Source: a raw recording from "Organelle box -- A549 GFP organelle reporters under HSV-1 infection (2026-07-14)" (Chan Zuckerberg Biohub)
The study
Live A549 human lung adenocarcinoma cells, each well carrying one GFP-tagged organelle marker, are left uninfected or infected with mCherry-tagged herpes simplex virus 1 (HSV-1) at MOI 3 and imaged on a spinning-disk confocal.

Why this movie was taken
It is one of 32 infected fields (wells C6, D6) for this marker, with 17 uninfected control fields (wells A6, B6), in a collection pairing organelle reporters with label-free phase, virus and nuclear signals. It was not chosen for what it shows and may be uneventful. Four panels of one field: top left, GFP-tagged ATP1B3 (plasma membrane marker), a maximum projection that may not span the cells' whole depth; top right, label-free phase, one plane; bottom left, the virus's mCherry, which reports infected cells, one plane; bottom right, Hoechst (DNA), one plane. There are 6 frames, at 0, 3, 6, 9, 12 and 15 h after virus was added; cells can move, divide or detach unseen between frames. 0.351 µm per pixel. Fluorescence has fixed contrast and gamma 0.7; the brightest parts can saturate. Bleaching, drift and focus are not corrected.

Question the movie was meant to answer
No specific question is stated; in general, do the plasma membrane marker, cell shape, viral signal and nuclei change over 15 h after HSV-1 is added, and if so when and in which cells?

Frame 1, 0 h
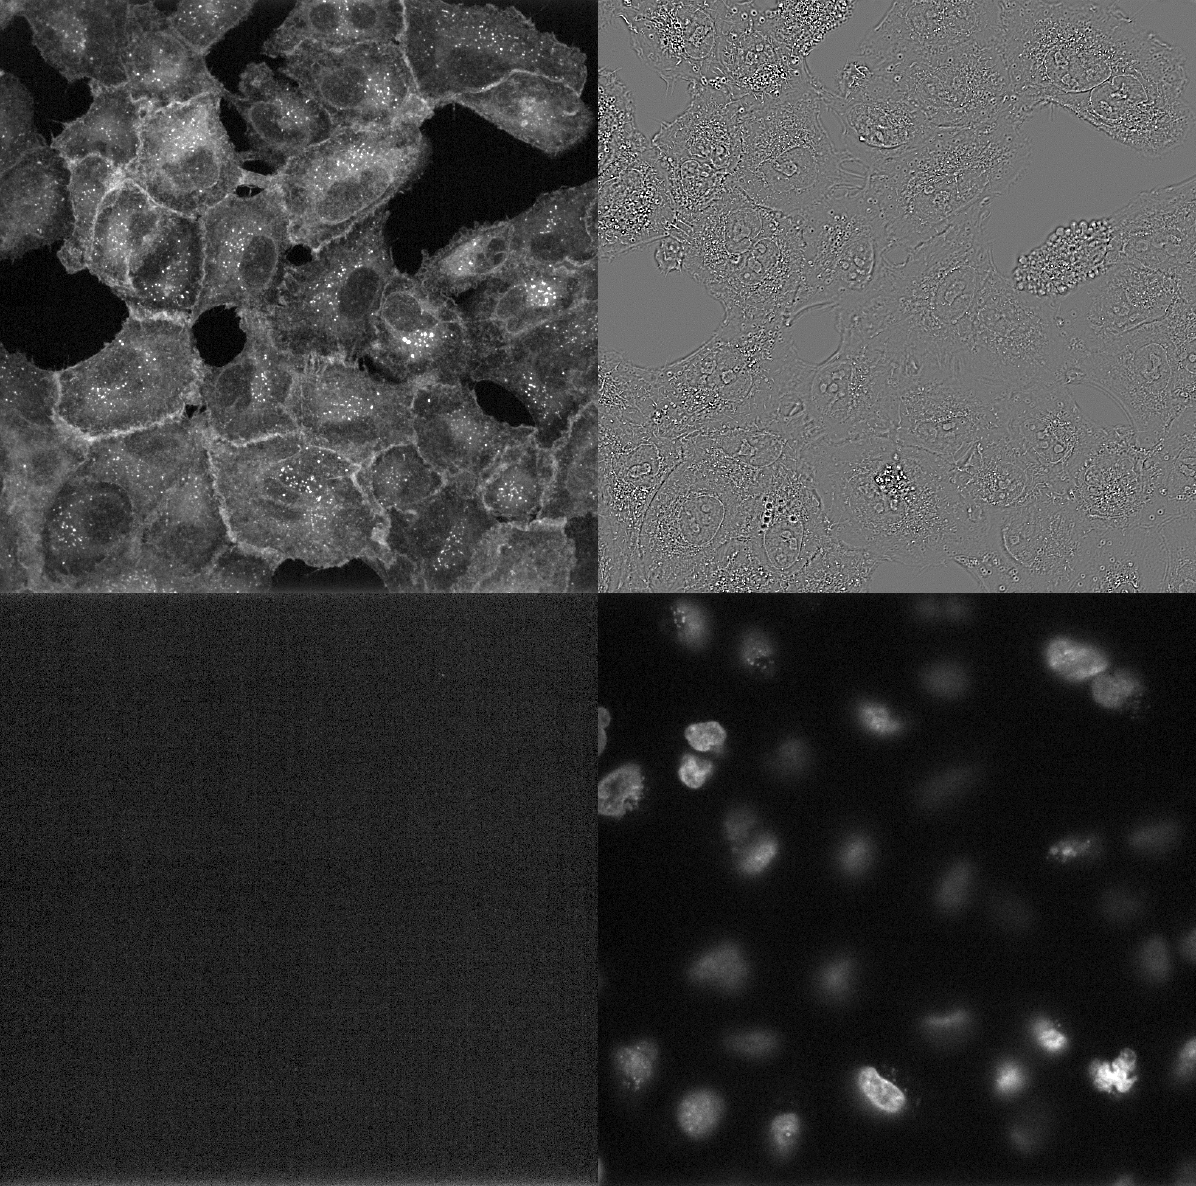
These A549 cells form an incomplete epithelial sheet, and their plasma membrane is reported by ATP1B3, the β3 subunit of the Na⁺/K⁺-ATPase. In other cells, the β subunit helps the catalytic α subunit fold and leave the ER, and the assembled pump then reaches the surface, where it sustains the ion gradients that set cell volume and membrane potential. β subunits of neighbouring cells can also bind each other and contribute to adhesion (PMC8192048).

ATP1B3 here is strongest along cell-cell borders, where two membranes meet, and fainter across the cell faces. Bright puncta clustered near many nuclei are probably endosomes, lysosomes or Golgi-derived carriers holding protein in transit or awaiting degradation. Most cells are flat and spread, with ruffled or spiky free edges around the gaps. Two look unusual before any viral effect could show: a strongly granular, blebby but attached cell bordering a gap, and an attached cell with a bright, many-lobed nucleus that lacks the compact plate of a mitotic cell. Similar granular cells occur in uninfected fields.

The experiment asks how HSV-1, which takes over nuclear transcription and membrane traffic, changes this organisation. No cell yet shows mCherry above background, as expected before viral gene expression, so this is the baseline. Uneven Hoechst sharpness partly reflects nuclei lying outside the single focal plane.

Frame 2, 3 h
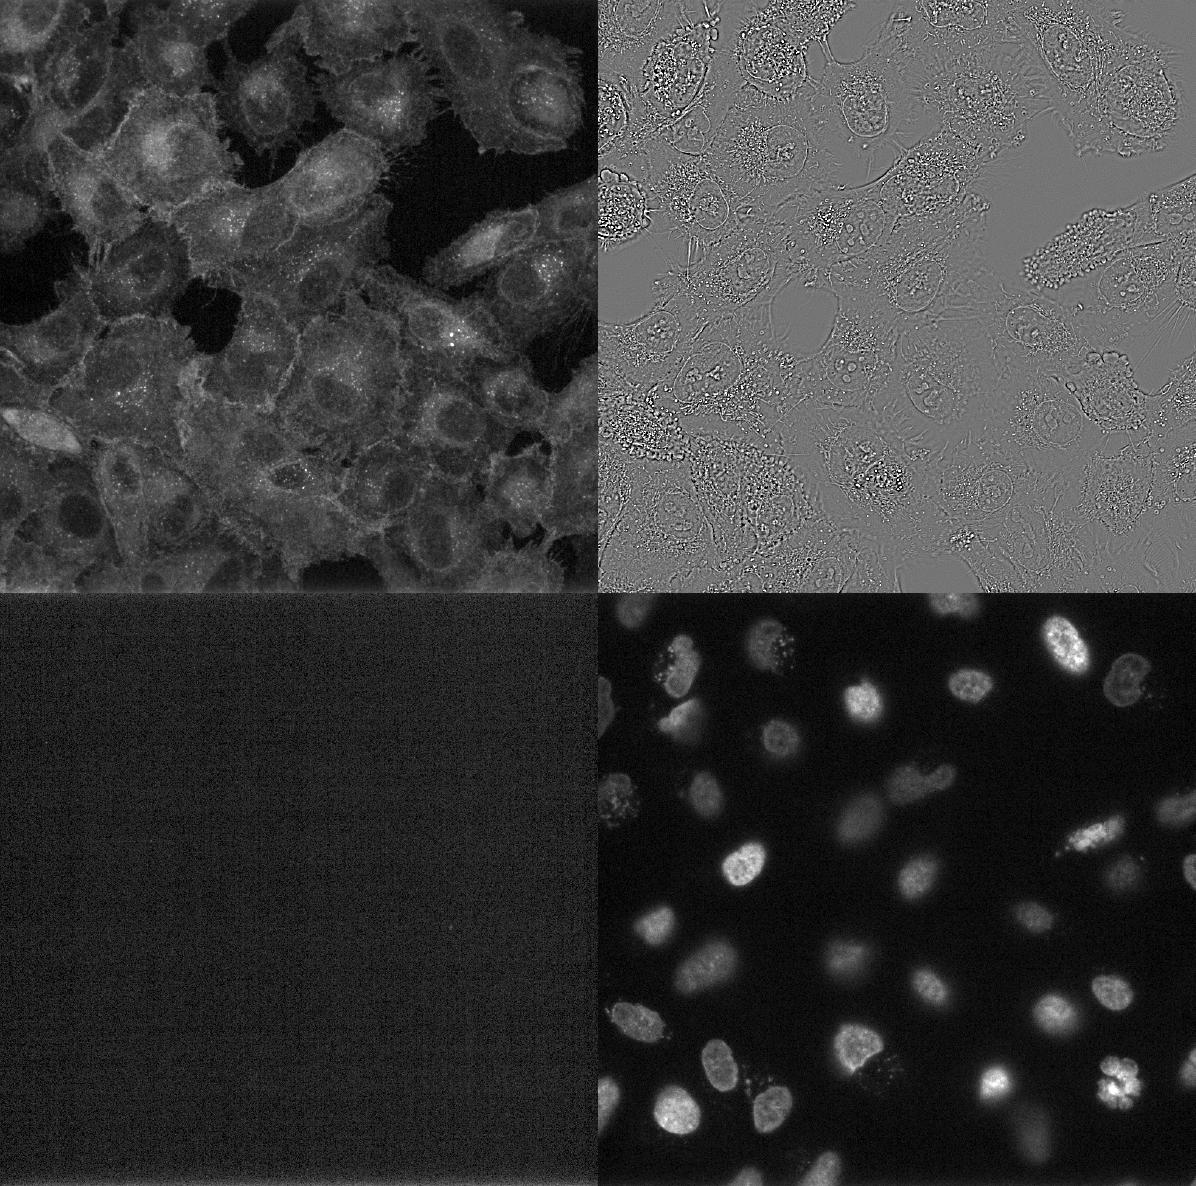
The cells are already losing ATP1B3 while the infection stays silent in the mCherry channel. ATP1B3 around the nuclei has fallen by about 30% in nearly all cells, and the continuous bright borders have become patchy. Uninfected fields imaged the same way lose only 0-6% over this interval and keep their borders, while other infected fields lose 20-30%, so bleaching alone does not explain the drop. It probably follows exposure to virus, although a difference in handling between wells cannot be excluded. Perinuclear puncta also become fewer, but they do so in uninfected cells too, so that change cannot be credited to HSV-1.

A viral cause is plausible this early: in fibroblasts, the vhs protein carried in by the virion removes about 30% of host mRNAs per hour and host transcription falls (PMC7925104), which would starve the surface of new pump subunits. Redistribution or removal from the membrane is also possible.

The sheet is rearranging rather than opening. Cells have shifted against their neighbours, small gaps have closed or changed shape, and many free margins now carry fine spikes, probably retraction fibres or filopodia left by moving edges. The cell with the lobed nucleus stays attached and spread, which argues against ordinary mitosis, and the granular cell has stretched further along the gap.

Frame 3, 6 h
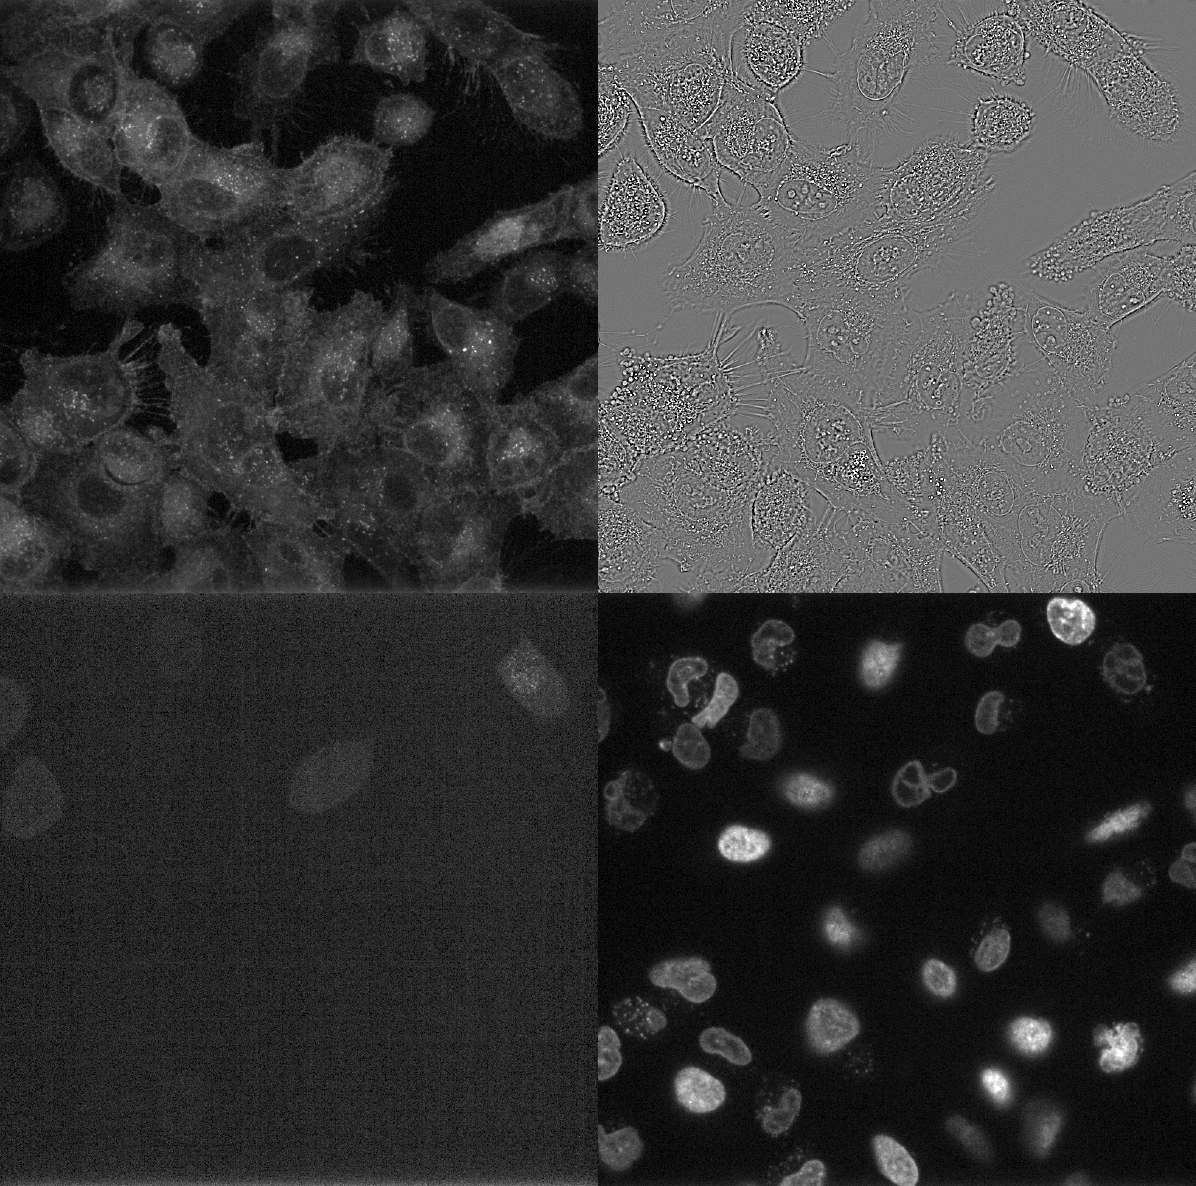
HSV-1 gene expression has now become visible. mCherry rises above background in a few cells, mostly in the upper part of the sheet, faintly filling the cell bodies. The brightest also has puncta near its nucleus, perhaps concentrated viral protein. The different onsets suggest infection is not synchronous even at MOI 3.

The clearest positive cells also have altered chromatin. In the central one, a two-lobed nucleus that was diffusely stained at 3 h now has DNA drawn into a thin rim and internal strands around dark spaces. In other HSV-1 infections, expanding replication compartments push host chromatin outward (PMC6832731), which is the likely process here. Similar rims in several nuclei with little or no mCherry suggest that the reporter lags; such rims are rare in uninfected fields.

Several upper cells have rounded and gaps have widened, whereas uninfected sheets close their gaps over the same hours. Retraction fibres span a gap lower in the sheet, so adhesion is weakening, but some mCherry-positive cells remain spread. ATP1B3 still marks surfaces, with few continuous borders, and has lost about another quarter of its signal. Uninfected cells dim much less, so this is not mainly bleaching; cell separation and reduced supply or removal of the pump probably both contribute.

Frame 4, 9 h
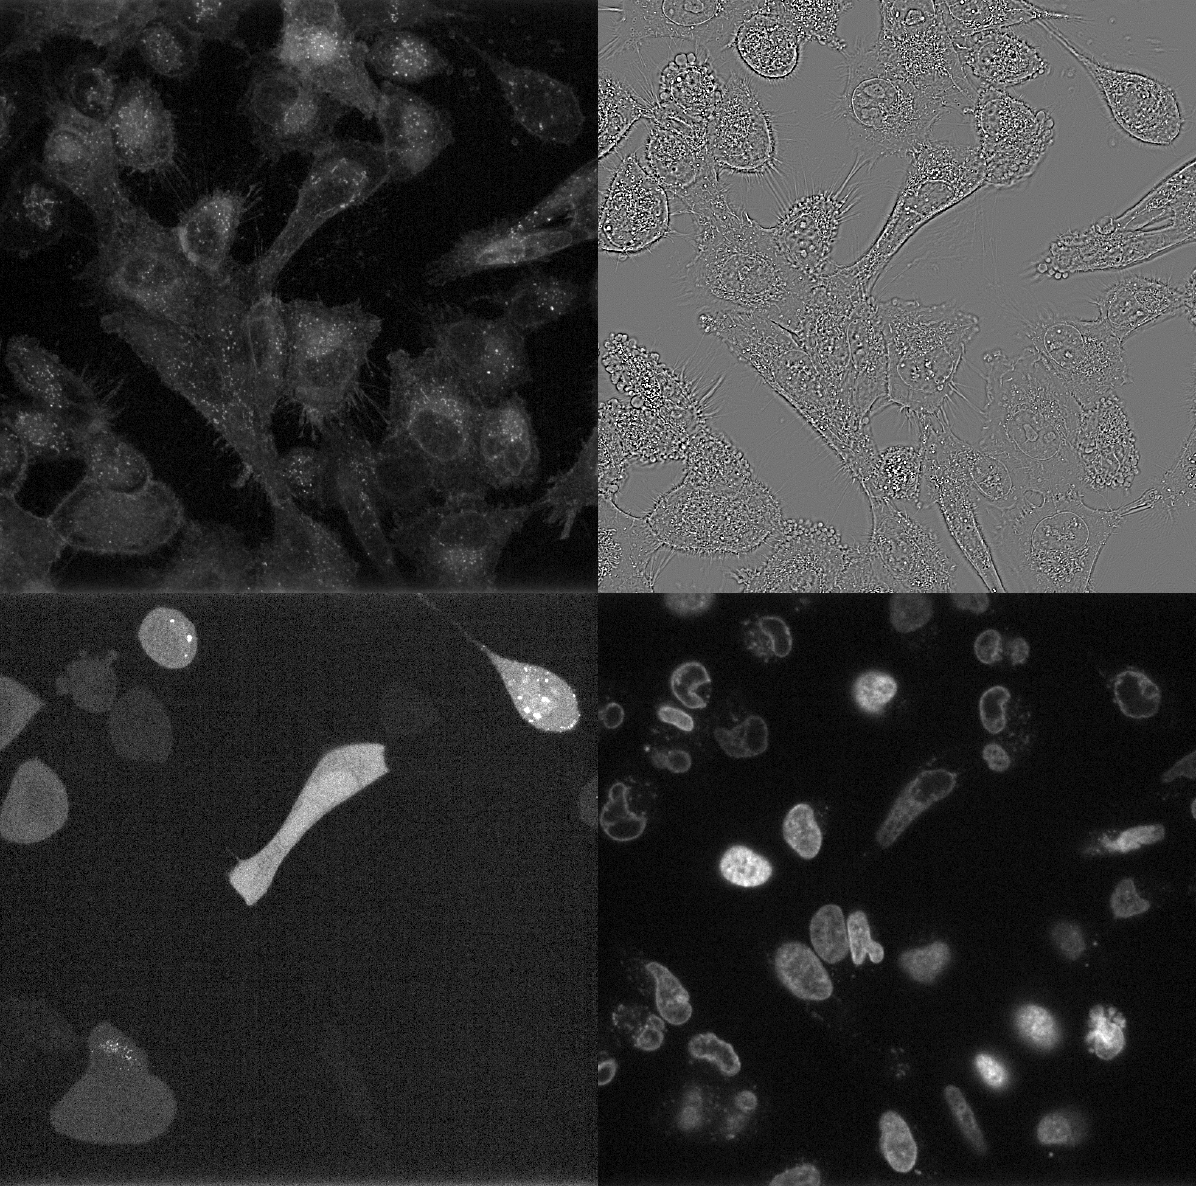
Viral gene expression is accelerating, but unevenly. mCherry has risen strongly in the central and upper-right cells that were faint at 6 h, and has appeared in further cells at the upper left and lower left, while much of the sheet stays dark. The upper-right cell now carries large mCherry puncta, possibly sites of viral protein or particle accumulation.

Its nucleus has lost most of its internal DNA strands, leaving a folded rim around a dark interior, as expected if viral replication compartments keep expanding. Several rimmed nuclei that lacked clear mCherry at 6 h now lie in positive cells, supporting reporter lag.

Strongly positive cells are changing shape in different ways. The central one has been drawn out rather than shrunk: its mCherry-filled body now tapers over about 75 µm, compared with about 35 µm at 6 h, and its nucleus is stretched along the same axis. The upper-right one has retracted, leaving a thin tail. Probably their cytoskeleton and adhesions are remodelling while remaining anchors hold. Gaps have widened and some margins bleb, though mCherry-negative cells change shape too. ATP1B3 persists as surface outlines and puncta but keeps dimming. The upper cell rounded at 6 h now looks broader, so that rounding was probably not terminal, although two nuclei lie within the outline and a neighbour may overlap it.

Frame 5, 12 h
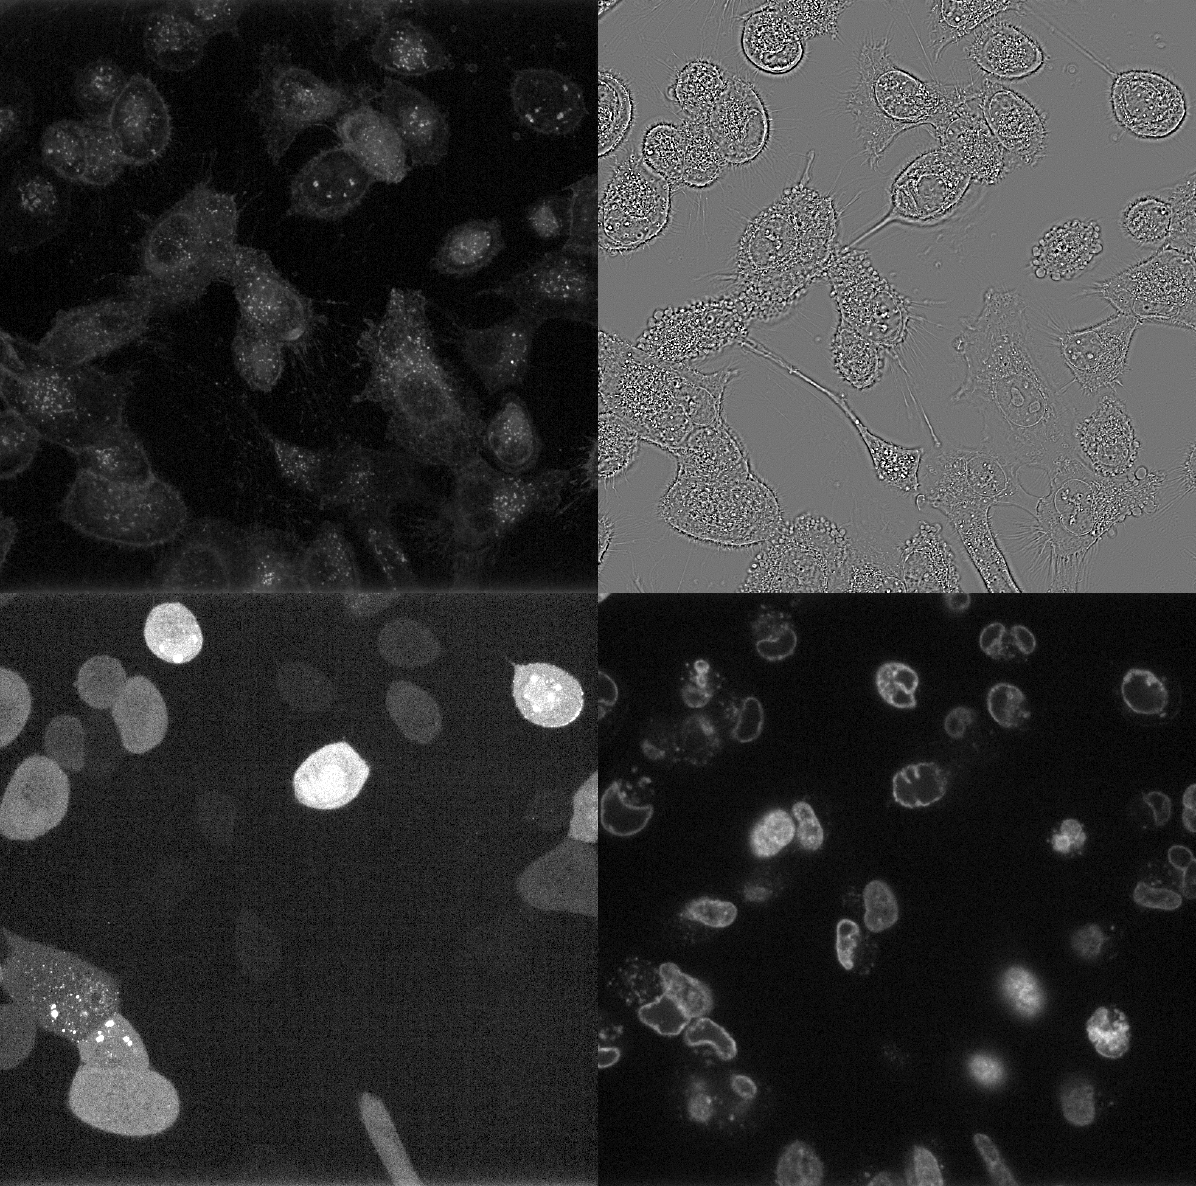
Infection has spread through much of the sheet, and strongly expressing cells are now rounding up. The central cell has pulled its stalk into a compact body held by a thin tether, its area almost halving from about 880 to 480 µm². Its mCherry looks much brighter, most of all over the nucleus, but the signal summed over the cell has hardly changed and part of it is saturated, so gathering of the same protein into a thicker body may explain most of the rise. The upper-right cell has also rounded. This probably reflects cytoskeletal collapse and loss of adhesion; in fibroblasts, HSV-1 vhs activity lowers expression of many integrin-adhesion genes (PMC7925104).

New mCherry has appeared in upper, right-edge and lower cells, while the upper-left group has brightened and become smoother-edged. One upper nucleus, diffuse at 9 h, now has a chromatin rim around dark spaces although its cell is only faintly positive, again suggesting that the reporter lags. Lower-left cells have gained mCherry puncta, probably viral assemblies or vesicles.

ATP1B3 still outlines rounded cells, but a few large puncta stand out in the two brightest ones, perhaps internalised membrane; they do not coincide with mCherry puncta in the upper-right cell, so bleed-through is unlikely. The sheet has split into tethered clusters. The blebbing, mCherry-dark cell with condensed DNA is the granular cell already present at 0 h. It has now contracted and may be dying, but its abnormality began before detectable infection.

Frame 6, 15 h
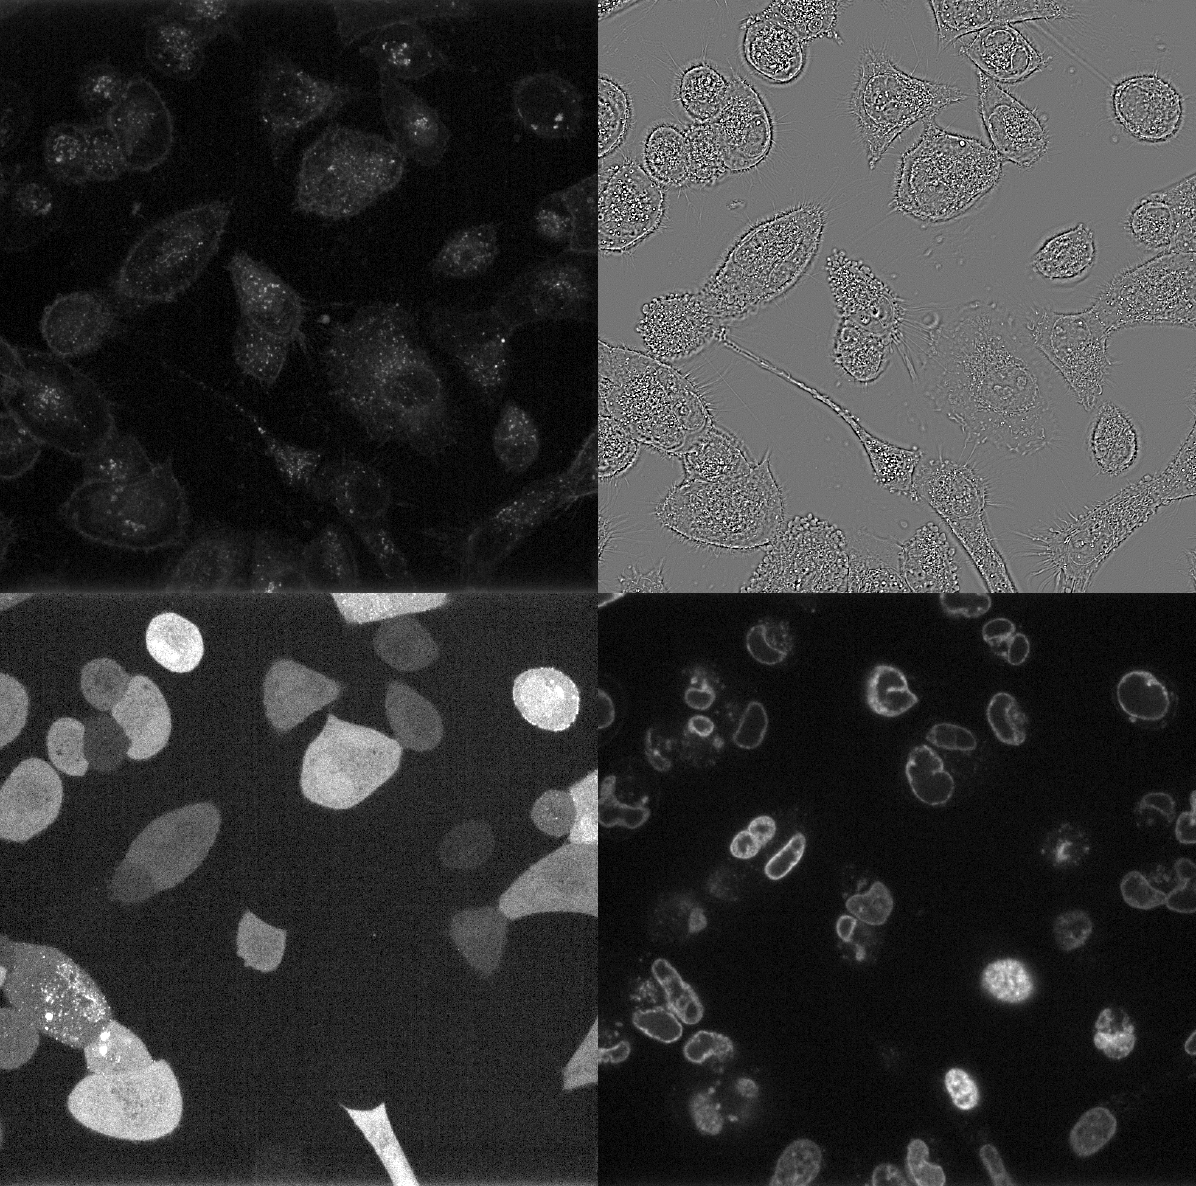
HSV-1 expression has reached most of the sheet, and one infected cell may have fused with its neighbour. The compact central cell has lost its tether. In its place, together with that of an adjoining, nearly mCherry-dark cell, lies one broad body with two rimmed nuclei and no clear internal ATP1B3 border, with mCherry extending over both nuclei. HSV-1 gB, gD and gH/gL can drive such fusion, but fusion is rare in ordinary HSV-1 infections (PMC5962101). The more dilute mCherry does not settle it: the cell had a similar area and brightness when spread at 9 h, so respreading alone would dilute it equally, and the fine ATP1B3 puncta remain mostly on the former neighbour's side. Either way, its 12 h rounding was not terminal.

Elsewhere infection is still advancing, and about three-quarters of clearly resolved nuclei now lie in mCherry-positive cells. The mid-left cells have become positive with rimmed chromatin, and the lower elongated cell has brightened strongly. The shrunken cell that was granular from the start is now faintly positive, so infection may have added to existing damage.

In the upper-right rounded cell most large mCherry puncta have gone, but large ATP1B3 puncta persist, so the two mark different structures. ATP1B3 outlines are now very faint across the sheet. A flat cell with diffuse chromatin remains mCherry-dark and well spread, so the response is still asynchronous.

